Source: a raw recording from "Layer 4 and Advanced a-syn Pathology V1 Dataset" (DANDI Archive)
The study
Alpha-synuclein preformed fibrils, which seed Lewy-like aggregates, were injected into mouse primary visual cortex (V1). Neuronal calcium was then imaged in vivo, in layer 4 at 3-6 months and in another mouse line at a later stage.

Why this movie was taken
It is one of many recordings made to follow V1 activity after injection; nobody chose it for what it shows. Live Scnn1a-Cre:GCaMP8s mouse 1998, 5 months after injection; whether it got fibrils or was a control is not stated. Two-photon imaging of GCaMP8s, targeted mainly to layer 4 excitatory neurons; it brightens when they fire and does not label aggregates. The run is labelled DG, read as drifting gratings; stimulus times are not stored. Left: fluorescence, fixed contrast. Right: the same field as dF/F against each pixel's 30th percentile in this clip, black 0% to white +153%; fine speckle is noise and embossed edges are tissue motion. Acquired at 10 Hz, 4 raw frames averaged per movie frame (0.4 s each); 150 frames, 0-59.6 s, cut from a 1500-frame run. Frames were rigidly aligned (largest shift 5 px) and smoothed. Averaging hides faster events. Spatial scale not recorded; the view may be rotated or mirrored.

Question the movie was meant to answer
Which labelled cells change in calcium signal during the run, when, and how are those changes distributed across cells and time?

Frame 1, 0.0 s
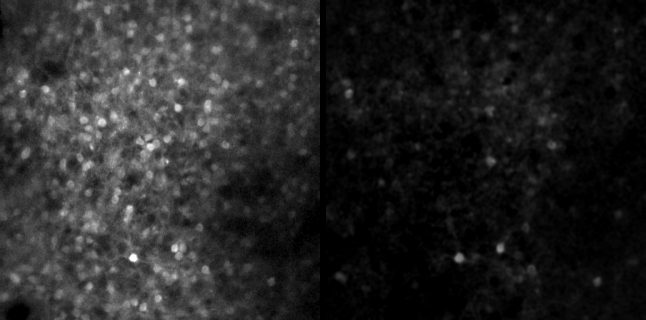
These are layer 4 excitatory neurons of mouse V1, the main cortical target of visual input relayed through the thalamus. Their small, crowded cell bodies lie in a glow of labelled dendrites and axons; the larger dark areas are probably blood vessels, and the many cell-sized gaps are probably cells that do not express the indicator. When thalamic and recurrent inputs drive a cell to spike, voltage-gated channels admit calcium, GCaMP8s binds it and brightens, and the signal falls as calcium is pumped out. In V1 generally, gratings recruit changing subsets of neurons according to orientation, direction and receptive-field position. Seeded alpha-synuclein could disturb that activity: in mouse somatosensory cortex, nine months after striatal fibrils, layer 2/3 neurons were more active and more synchronous (PMC8643497). This mouse's treatment is unknown, however, and aggregates are unlabelled.

At this moment activity is sparse. Most somata sit near their own baseline, while two neighbouring neurons are clearly elevated and a handful of scattered cells are weakly so. A faint process seems to lead from the brightest soma, suggesting calcium is raised in a dendrite too. Many cells bright in raw fluorescence show little dF/F, so their brightness probably reflects indicator level or resting calcium rather than current firing. The clip was cut from a longer run, so these elevations may be decaying from earlier spikes, and nothing here ties them to a grating.

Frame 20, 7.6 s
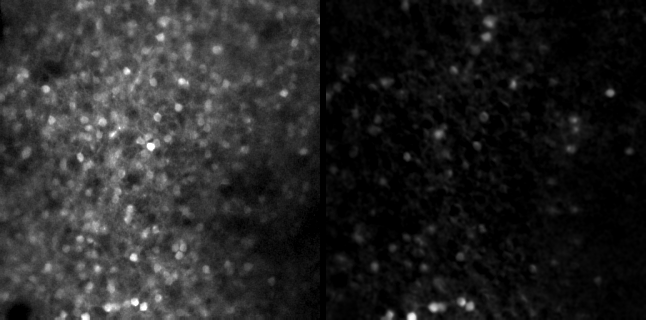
Layer 4 fired in three bouts that recruited largely different neurons. The first was small: from 0.4 to 1.6 s the neuropil glowed weakly, the starting pair rose further, and a few other cells joined, including one far from the pair. By 2.4 s all had faded and the neuropil was quiet.

By 3.6 s a dozen or more neurons had risen together, most of them clustered around that first pair, with a few outliers, and one of the pair was boosted again. The glow between these somata, from dendrites and axons, rose with them and collapsed between 4.0 and 4.4 s, while the somata dimmed gradually through 6.4 s. That fits a brief shared volley followed by slower somatic calcium clearance and indicator unbinding.

At 6.8-7.2 s the neuropil glowed broadly again as a third group fired: a row of cells along the field's edge near the large vessel, plus scattered cells elsewhere. Two cells of that row had also fired in the second volley, so the groups overlap slightly. By 7.6 s the glow is fading while the row stays raised. Neighbouring cells probably share thalamic input from nearby visual space, so a changing grating could switch groups, but spontaneous activity or a change in arousal could too. Slight tissue motion at 7.2-7.6 s makes the faintest changes unreliable.

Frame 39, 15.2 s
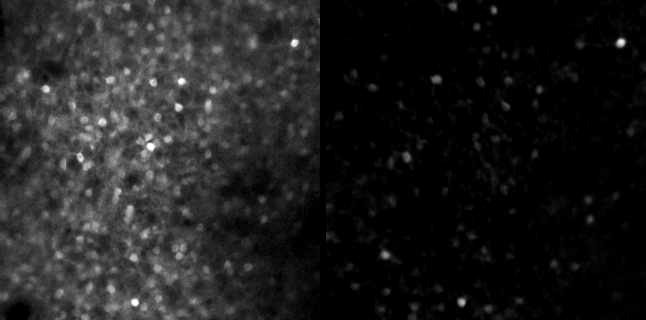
Layer 4 has moved from the edge row to a short-lived central ensemble and then to sparse, scattered firing. The row near the large vessel faded unevenly: most of its cells had dimmed by 8.8 s, but one stayed high through 11.2 s, probably because it kept spiking. Another fell to a low at 10.4 s, began rising again at 11.2 s and climbed steeply from 12.8 s to a plateau at 13.2-14.0 s, which suggests new input rather than slow clearance.

After a weak, broad glow at 9.2 s and a lull at 10.0 s, the neuropil brightened broadly at 11.2 s with only a few somata strongly active, including the brightest central cell. By 11.6-12.0 s a compact set of neurons around that cell had joined, with lit processes between them, so the broad input did end in clustered firing. By 12.8 s the neuropil was quiet and the set was fading.

At 13.2 s two outlying cells rose within one step as a weaker glow returned, and at 14.8 s another broad glow coincided with a lone cell near the opposite edge, which is the strongest responder at 15.2 s. Shared neighbourhood input could explain the central set but not these scattered cells; differing feature preferences or spontaneous firing fit them equally well.

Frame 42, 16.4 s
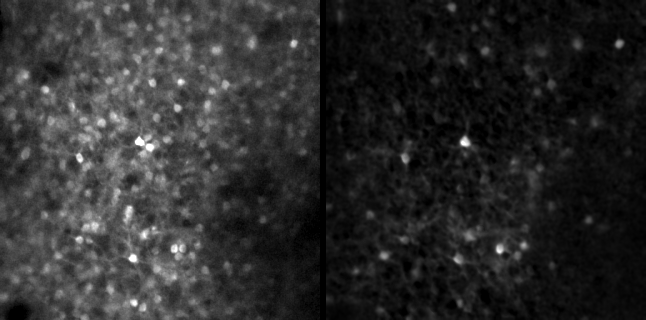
Layer 4 has entered another shared volley after a brief lull. At 15.6 s the neuropil was at its quietest so far and only fading somata stood out. By 16.0 s the dendrites and axons had begun to brighten, most clearly around a lower group of cells, where one soma and its attached process were already rising. By 16.4 s the glow is broad, and several cells in that group are active together with a central neuron that sits beside the cell brightest in raw fluorescence. The lower group includes both neurons that were raised at 0 s, so the same pair has been recruited again.

The central neuron climbs steeply within about 0.4 s and its process brightens too, probably because spikes carried calcium into a dendrite. Many other somata stand out as dark gaps in the glowing neuropil, so widespread input is probably driving only a minority to fire strongly. Meanwhile the lone cell near the edge dims gradually, consistent with calcium clearance after earlier spiking.

Local grouping has returned alongside scattered responders, which fits a new stimulus or a spontaneous network event.

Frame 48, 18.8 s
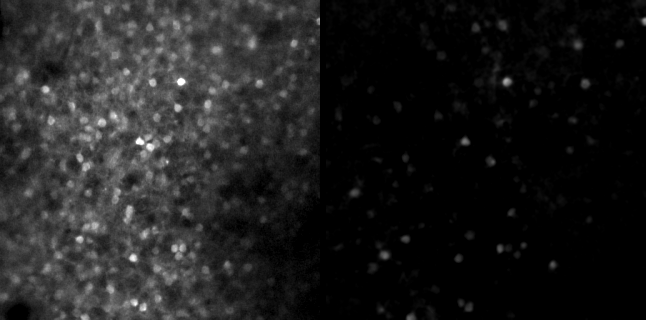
The volley has ended, and layer 4 is handing over to a different, scattered set of neurons. The dendrites and axons quieted first: their broad glow was weaker by 16.8 s and mostly gone by 17.2 s. Somatic recruitment outlasted that peak slightly, with several more cells lighting up at 16.8 s on the side of the lower group away from its brightest cell.

The central neuron and the lower group then dimmed together, slowly, through 18.8 s. Such a smooth, shared decline fits calcium clearance and indicator unbinding after a burst, though sparse continued spiking could prolong it.

New firing began before those signals had cleared. A few scattered cells rose at 18.4 s and others at 18.8 s, including a bright one above the centre, while one fading member of the lower group brightened again. The neuropil stayed quiet, so this probably reflects weaker or less synchronous input than the volley; a stimulus change remains possible but untested.

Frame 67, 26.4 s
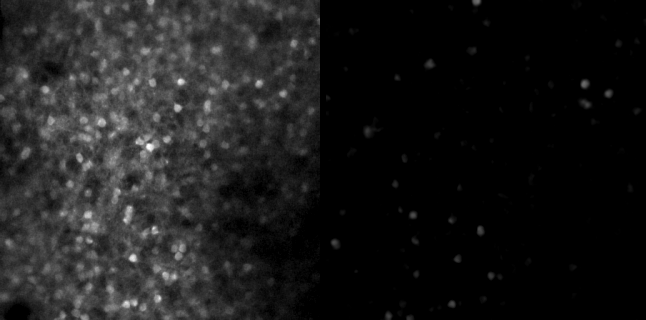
Layer 4 built up to another shared volley, with its strongest firing among the lower cells, and has now fallen back to scattered, fading somata. First, modest neuropil activity at 20.0 s accompanied a different scattered set of neurons, then quietened by 21.2 s. From 22.4 to 23.2 s the labelled dendrites and axons brightened weakly and broadly with few strong somata, as at 11.2 s, probably reflecting input that was mostly subthreshold in these cells or firing outside the plane. A distant pair began to rise within that glow.

By 24.0 s, with the neuropil quiet, local groups were active: a short row of edge cells on the large vessel's side, a strong lone cell, and the distant pair. The row includes cells that fired together at 7.6 s, so part of that group has been recruited a second time. At 25.2 s the neuropil glowed again and many more lower neurons fired, including two touching cells. By 26.4 s the glow was gone and those somata had dimmed, while the distant pair, joined by a neighbour, stayed raised. One of that pair had also been active at 18.8 s and faded between, so neurons are re-recruited in changing company. These volleys have no obvious regular spacing, leaving gratings and spontaneous events both possible.

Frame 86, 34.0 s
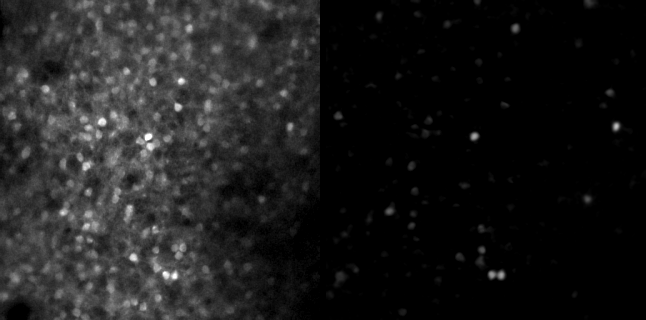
Layer 4 passed through two more bouts of broad neuropil activity with a quiet gap, each accompanied by a different mix of neurons. Dendrites and axons glowed weakly at 27.6 and 28.8 s, but the strong somata changed between those times, so this was probably successive recruitment rather than one fading volley. In the distant group, one member brightened while another faded and a new neighbour joined.

After the lull at 30.4 s, a faint broad glow at 31.2 s brought that distant member back sharply. By 31.6 s the glow had gone and one soma stood in a small halo, perhaps its own dendrites or out-of-focus neighbours. By 32.8 s the neuropil glowed broadly and lower cells rose, including the same two touching neurons that fired at 25.2 s. Their repeated co-activation suggests shared input, though optical overlap may exaggerate it.

The volley also recruited a neuron next to the central one of 16.4 s. It doubled between 32.8 and 33.2 s, at the tail of the glow, and is still strongly raised at 34.0 s, when the glow has gone and the touching pair is dimming. It had been raised near 29 s too. Its late brightness is therefore mostly slow clearance after the volley, while the central neuron itself stays silent.

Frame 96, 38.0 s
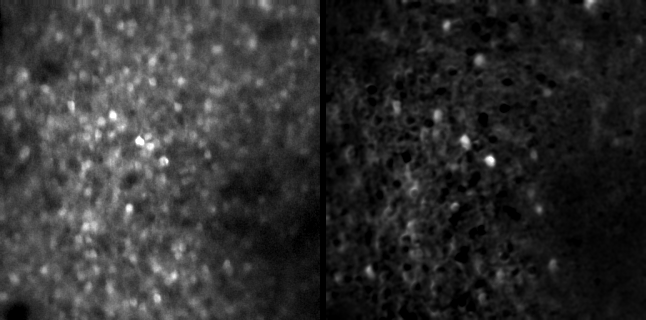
Layer 4 went through another broad bout of activity, and the tissue then moved, so the end of that bout and what followed are harder to read. At 34.8-35.2 s the dendrites and axons glowed and a different scattered set rose, including a strong cell toward the field's far side and two close neighbours in a lower group. The central neuron's neighbour kept fading through it and was not re-recruited. At 35.6 s the whole field smears, so the drop in glow and somata by 36.0 s is partly real and partly blur.

From 36.4 s the image is sharper but the focal plane has shifted: many weak somata appear together, and by 38.0 s numerous cell-sized dark gaps stand out. Cells leaving the plane could make those gaps, so they do not show silencing, and the renewed glow is uncertain. The central neuron of 16.4 s, raised from 37.2 to 38.0 s, probably fired again, because it was visible throughout. One of the two touching lower cells also rose at 37.2 s while its partner stayed at baseline. The brightest cell, new at 38.0 s just beyond the central cluster, may have fired or moved into focus. The mouse probably moved; in other mice, running raised layer 4 excitatory activity during visual stimulation (PMC5030095).

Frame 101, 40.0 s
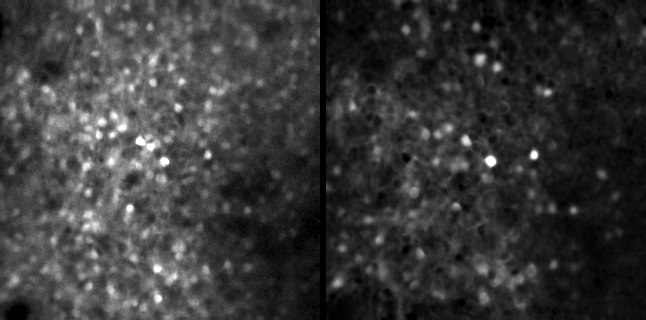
Layer 4 is probably in a sustained, spatially spreading bout of activity, the strongest so far, as the tissue settles back toward its usual plane. The brightest neuron beyond the central cluster strengthened by 38.4 s and stayed high to 40.0 s while the focus changed around it, which makes repeated spiking likelier than a brief passage into the plane. At 38.8 s a neighbour farther out lit abruptly, with a pair within the central cluster; the neighbour has stayed bright while the pair has since partly faded. The central neuron dipped to 39.2 s, then rose again by 40.0 s, though motion could contribute.

Later, two adjacent upper cells strengthened, and by 39.6-40.0 s many lower neurons and the surrounding dendrites and axons rose too. The dark, cell-sized gaps are fewer, so refocusing explains some of the weaker gains. Arousal or movement could prolong firing like this, as could visual drive, but neither was measured here.

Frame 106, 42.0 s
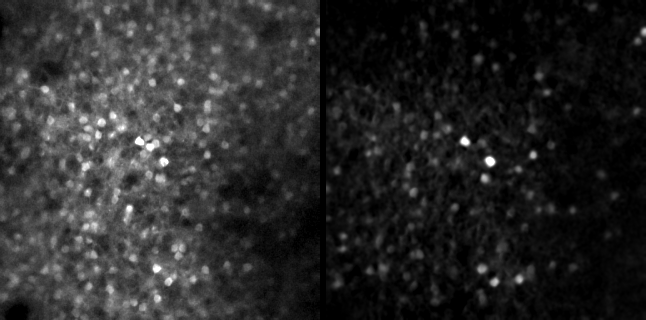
Layer 4's broad activity stepped down rather than collapsing, leaving a few neurons strongly active. The glow of dendrites and axons peaked at 40.4 s, fell by nearly half by 40.8 s, held at that level to 41.6 s and is still fading at 42.0 s. Because dark, cell-sized gaps reappeared at 40.4 s and cleared with the first drop, refocusing probably contributed alongside reduced input; the tissue had not fully settled at 40.0 s.

The central neuron rose strongly by 40.4 s and stayed high, next to the brightest neuron beyond the cluster, which has now been raised for about 4 s. Both remain bright in the steadier plane, supporting real, probably repeated spiking, although saturation of the display could hide some decay. A third cell alongside climbed from 40.4 s, peaked at 41.2-41.6 s and is only starting to dim. The upper pair faded, as expected from calcium clearance, and the farther neighbour dimmed only partly, with a small second rise at 41.2 s that suggests further spikes.

Recruitment continued as the glow weakened: a cell at the far upper edge lit from 40.4 s and peaked at 41.2 s, two lower neurons stood out at 40.8 s, and another between them strengthened by 42.0 s. Local firing therefore outlasted the peak of the broad bout.

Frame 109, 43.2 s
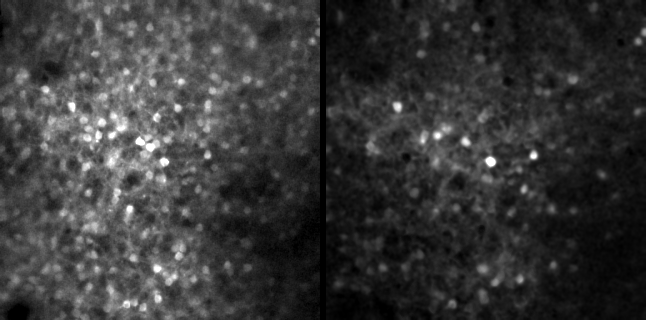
Layer 4 has been drawn into a new shared volley after a short lull. At 42.4 and 42.8 s the dendrites and axons were quiet and the lower trio dimmed, as did the central neuron and the third cell alongside the brightest one, probably as calcium cleared. The brightest neuron has now stayed near display saturation for about 5 s, so it probably kept spiking through the lull.

By 43.2 s the neuropil glows broadly, most strongly around the central cluster, within a single 0.4 s step. A small group of adjacent neurons in that cluster brightens with it, as do a cell farther out on each side. Both of those outer cells had begun rising slightly by 42.8 s. The cells keep their positions and stay sharp, so unlike at 38.0 s, synchronous input and firing explain this better than a focus shift. The fading lower trio is not clearly re-recruited, so this volley again favours a different subset.

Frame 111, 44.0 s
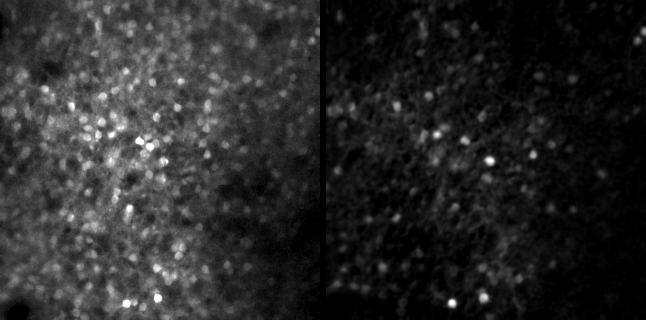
Layer 4's volley lasted less than a second and has mostly collapsed, and its last recruits peaked a step after it began. At 43.6 s the dendrites and axons still glowed while two cells at the far edge of the lower group, which had started to rise at 43.2 s, more than doubled, as one cell above the central cluster strengthened. Their later peak could reflect later input, or more spikes adding to calcium that was already rising.

By 44.0 s only about a third of the glow is left. The central cluster and the outlying cells on either side have dimmed, while the two late lower cells remain bright, as expected from their more recent firing. The persistently bright neuron has dropped below display saturation for the first time in several seconds, most clearly in raw fluorescence, so its spiking has probably slowed. Slight tissue movement in this last step may exaggerate that shared drop, so its speed is not a clean measure of calcium clearance.

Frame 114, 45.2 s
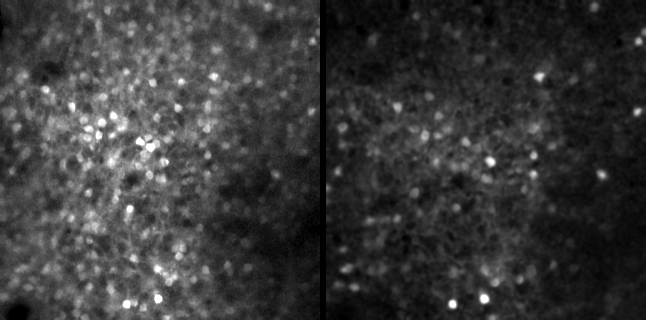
Layer 4 has ramped into another shared volley, little more than a second after the last one broke up. Unlike the single-step onset at 43.2 s, this one built over three steps: from a low but not silent level at 44.4 s, the glow of dendrites and axons grew through 44.8 s, first among the lower cells, and is broad by 45.2 s. Scattered neurons on the field's sparsely labelled side climbed in parallel: one above and beyond the persistently bright cell, one just beyond it, one farther out and one at the edge. Because soma and neuropil signals rose together, the movie does not show these cells firing first; a gradually building or imperfectly synchronous input would recruit both. A few central-cluster neurons are newly raised at 45.2 s.

The persistently bright neuron dipped at 44.4 s and then recovered, so its apparent slowdown was brief or partly due to motion. One of the two late lower cells brightened further after the previous volley, implying continued spiking, while its partner has stayed high. Tissue settling may add to the glow, but the cells keep their positions.

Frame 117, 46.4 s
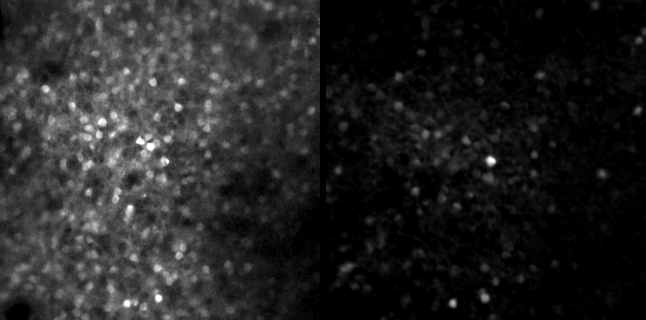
Layer 4's volley held for most of a second and then ended quickly, while one neuron kept its calcium high throughout. Dendrites and axons still glowed at 45.6 s, although the local glow among the lower cells was already weakening, and at 46.0 s the remaining activity was mainly around the central cluster. Most of the fall came in the last step, leaving the neuropil nearly dark at 46.4 s. No strong new group of neurons was recruited.

The persistently bright neuron stayed near display saturation while its neighbours faded, so it probably kept spiking. This strengthens the view that its dip at 44.4 s was brief or partly motion, and that its firing does not depend on the shared volleys. The outlying cells and the two late lower cells dimmed over several steps from 45.6 s, consistent with calcium clearance once firing slowed; the plane is steady here, so focus is not needed to explain it.

Since the tissue movement the layer has been in a more active state. The field-average calcium rise has run about three times its earlier level, and about twice as many somata are raised at any moment. Nearly all labelled cells and the neuropil shifted up, as a rise in arousal or network drive would do, though a small lasting change of plane could add to it.

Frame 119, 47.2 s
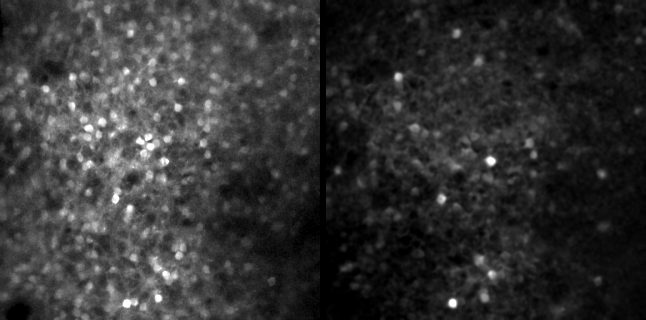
Layer 4 has started another shared volley, under two seconds after the last one was still glowing. At 46.8 s the network was near its lull, with only a faint rise in the neuropil above the central cluster. By 47.2 s the dendrites and axons glow broadly, and a scattered set of neurons has lit up in that single step: one at the upper edge, one below the central cluster, and two close neighbours in the lower group. A cell on the large vessel's side, already weakly raised, also brightens strongly, perhaps because it was spiking before the volley.

The two late lower cells now respond unequally: one is driven back to display saturation while its partner regains only about half its earlier rise. They probably share some input, but not in a fixed proportion. The persistently bright neuron remains at display saturation, which would hide any added response.

Dark, cell-sized gaps accompany the glow, so a small focus shift may contribute, but the strongest somata are sharp and brighten in raw fluorescence too, favouring real firing.

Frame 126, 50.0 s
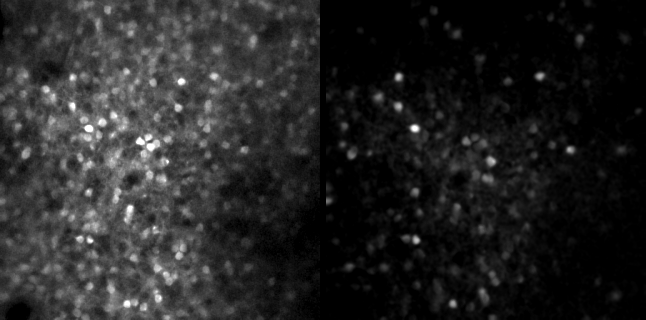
Layer 4 sustained this bout for more than two seconds, with different neurons taking over the firing while dendrites and axons stayed broadly active. At 47.6 s a cell on the large vessel's side jumped to display saturation within one step. Fine processes around it brightened, clearest at 48.0 s, so a strong burst probably carried calcium into its dendrites. A lower cell on that side lit at 48.0 s, and by 48.8 s several of their neighbours had joined. Meanwhile the cell below the central cluster and the two lower neighbours faded.

A far upper cell strengthened by 49.2 s with members of the central cluster. The persistently bright neuron dimmed steadily from 47.6 s, was weak by 48.8 s and had risen again by 50.0 s, so its long activity had a real lapse followed by probable renewed spiking.

At 50.0 s the neuropil is largely quiet while many somata remain raised, consistent with slower somatic clearance, though a focus shift may deepen the abrupt background drop.

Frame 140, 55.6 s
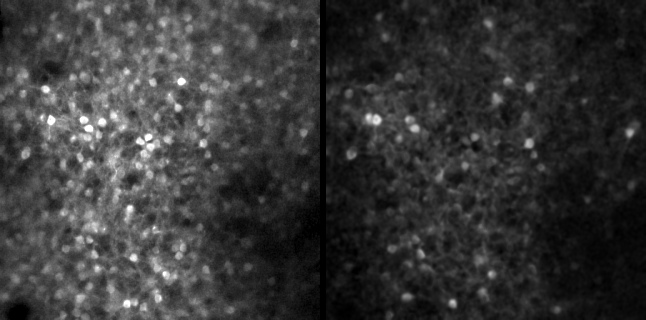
Layer 4 went from one broad volley through quieter, local firing to a deep lull, and has now entered another broad bout. At 50.8 s dendrites and axons glowed, with two cells on the sparsely labelled side prominent: one with little earlier activity, and the farther neighbour that first lit at 38.8 s, now recruited again. Both stayed bright at 52.0 s after the neuropil quietened, while most earlier somata had faded.

By 52.8 s, and more strongly at 53.6 s, several neurons in and around the central cluster rose with only modest neuropil activity, suggesting input to a limited subset. The dark soma beside them does not show inhibition, because motion or focus could place it below baseline. By 54.8 s nearly all these cells had dimmed together, as expected if firing slowed and calcium cleared.

At 55.6 s the glow has returned with a different set: two adjacent cells on the large vessel's side, another close pair nearby, and a far-edge cell. One of the first pair has bright processes, probably reflecting dendritic calcium from a strong burst. Cell-sized dark gaps suggest that refocusing inflates the weaker rises.

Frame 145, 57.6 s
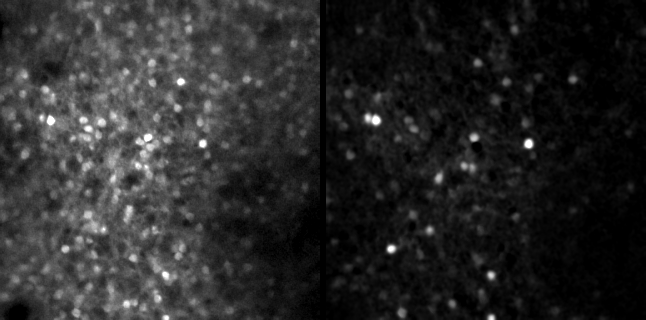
Layer 4's broad volley weakened over about a second and was then renewed, while a few neurons kept calcium high throughout. The glow of dendrites and axons eased from 55.6 s but was still clear at 56.8 s. At 57.2 s it jumped back almost to its starting strength for one step, and only by 57.6 s has it mostly gone.

The adjacent pair on the large vessel's side brightened further as the first glow eased and stayed high to 57.6 s, while a cell on the sparsely labelled side of the central cluster climbed to display saturation by 56.4 s and held there. One of the two touching lower cells also stayed raised while its partner remained at baseline, so those two do fire separately. These sustained cells probably kept spiking. The close pair nearby and the far-edge cell dimmed, as expected from calcium clearance.

The second glow came with its own recruits at 57.2 s: two touching cells below the central cluster, an upper cell and a lower-edge cell. A lower cell on the vessel side also strengthened and stayed bright to 57.6 s. This looks like a second broad input reaching a selective set of cells.

The dark soma beside a brightening cluster cell has deepened. Refocusing could cause this, as could reduced firing in a cell whose frequent activity had raised its baseline.

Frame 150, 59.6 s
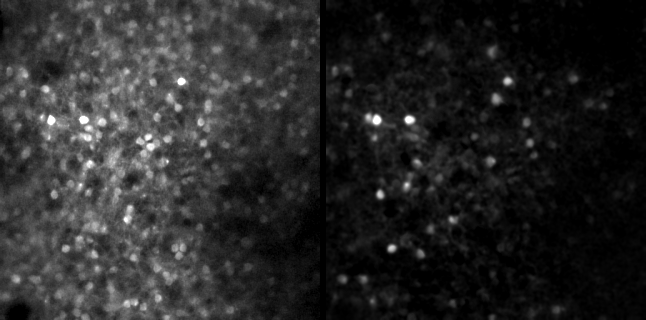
Layer 4 relaxed into a short lull, then fired one more brief volley that passed activity to a partly different set. Most active somata, including the adjacent pair on the large vessel's side, dimmed through 58.4 s, consistent with calcium clearance. At 58.8 s dendrites and axons glowed broadly for a single step, and the brighter member of that pair returned to display saturation, so it probably spiked again. A neighbour toward the central cluster began rising then and saturated by 59.2 s, after the glow had gone. Fine processes beside these cells also brightened, probably carrying dendritic calcium. Meanwhile the cell on the sparsely labelled side faded without being re-recruited.

Several lower cells strengthened through 59.6 s, so somatic firing again outlasted the neuropil peak. The dark central soma returned to its baseline as the volley arrived, while its neighbour dimmed; renewed firing or a focus shift could explain that.

The clip ends with selective firing still under way; without stimulus times, grating responses and spontaneous activity remain inseparable.

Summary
Layer 4 excitatory neurons integrate thalamic and recurrent input. Their spikes admit calcium that GCaMP8s reports, and the signal fades as calcium is cleared and the indicator unbinds. Two neighbouring cells were raised at 0 s. A clustered volley at 3.6-4.0 s was followed by a broad bout at 6.8-7.2 s with a row of cells along the large vessel, a central ensemble near 11.6 s, and scattered firing to 15.2 s. Broad activity in dendrites and axons recurred at irregular intervals, including 16.4, 25.2, 32.8, 43.2, 45.2, 47.2, 55.6, 57.2 and 58.8 s. It often lasted under a second, though the bout from 47.2 s exceeded two. Each episode favoured a partly different minority of neurons, sharing at most about a third of its strong cells with the one before, and somata usually stayed raised after the glow faded, as at 26.4 s. From 35.6 s the tissue moved, probably with the mouse. From about 38 s the layer was in a more active state: the field-average rise went from about 5% to 14-15% and the number of raised somata about doubled, easing only partly by the end. One neuron stayed strongly active across several volleys until about 48 s. Selective firing was still under way at 59.6 s.

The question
The movie answers this partly. It shows clearly that activity is sparse, shifts between cells, recurs in irregular broad bouts and steps up after the movement. Active cells are sometimes clustered (4.0, 7.6, 11.6, 16.4 s) and sometimes scattered (15.2, 26.4 s). Individual cells range from brief responders to the neuron raised through 42.0 and 47.2 s, and some are re-recruited with different partners: the starting pair at 16.4 s, part of the edge row at 24.0 s, the central neuron at 37.2 s. The frames at 26.4, 42.0, 47.2 and 59.6 s show how much the active set changes. Weak changes from 35.6 to 40.4 s are uncertain because of blur and a focus shift. Averaging to 0.4 s hides firing order and spike counts. Without stimulus times or treatment, grating tuning and alpha-synuclein effects cannot be assessed.

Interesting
1. The whole layer became more active after the movement, and one neuron beyond the central cluster, never strongly active before, stayed raised from about 38 to 48 s with a brief dip, across both volleys and lulls. Arousal is a natural explanation: in other mice, running raised layer 4 excitatory activity mainly during visual stimulation (PMC5030095). The step and the sustained elevation are fairly certain, because nearly all cells shifted up and the plane largely returned; the cause is not. Analyse the full run against stimulus, running and pupil, then record spikes by targeted patching.

2. Neuropil and strong somatic activity separate: broad glow with few strong somata (11.2, 22.4 s), and new somatic firing without it (18.8 s). In layer 2/3 of V1, neuropil fluctuations are likewise coherent over wide areas and less tightly tied to single cells (PMC5519560). This could reflect widespread weak input versus selective local drive. I am moderately confident, since out-of-focus cells and motion contribute. Test with soma-targeted GCaMP, axonal imaging of thalamic inputs, and neuropil-corrected traces.

3. Two touching lower neurons fired together at 25.2 and 32.8 s, yet one rose alone at 37.2 s and the other alone from 55.6 s. They are therefore separable cells whose coupling depends on the event, which suggests flexible ensembles, though this rests on few events and the first separation fell during a focus shift. Look for repeated groupings in the unaveraged 1500-frame run against shuffled controls, then stimulate one cell of such a pair optogenetically.

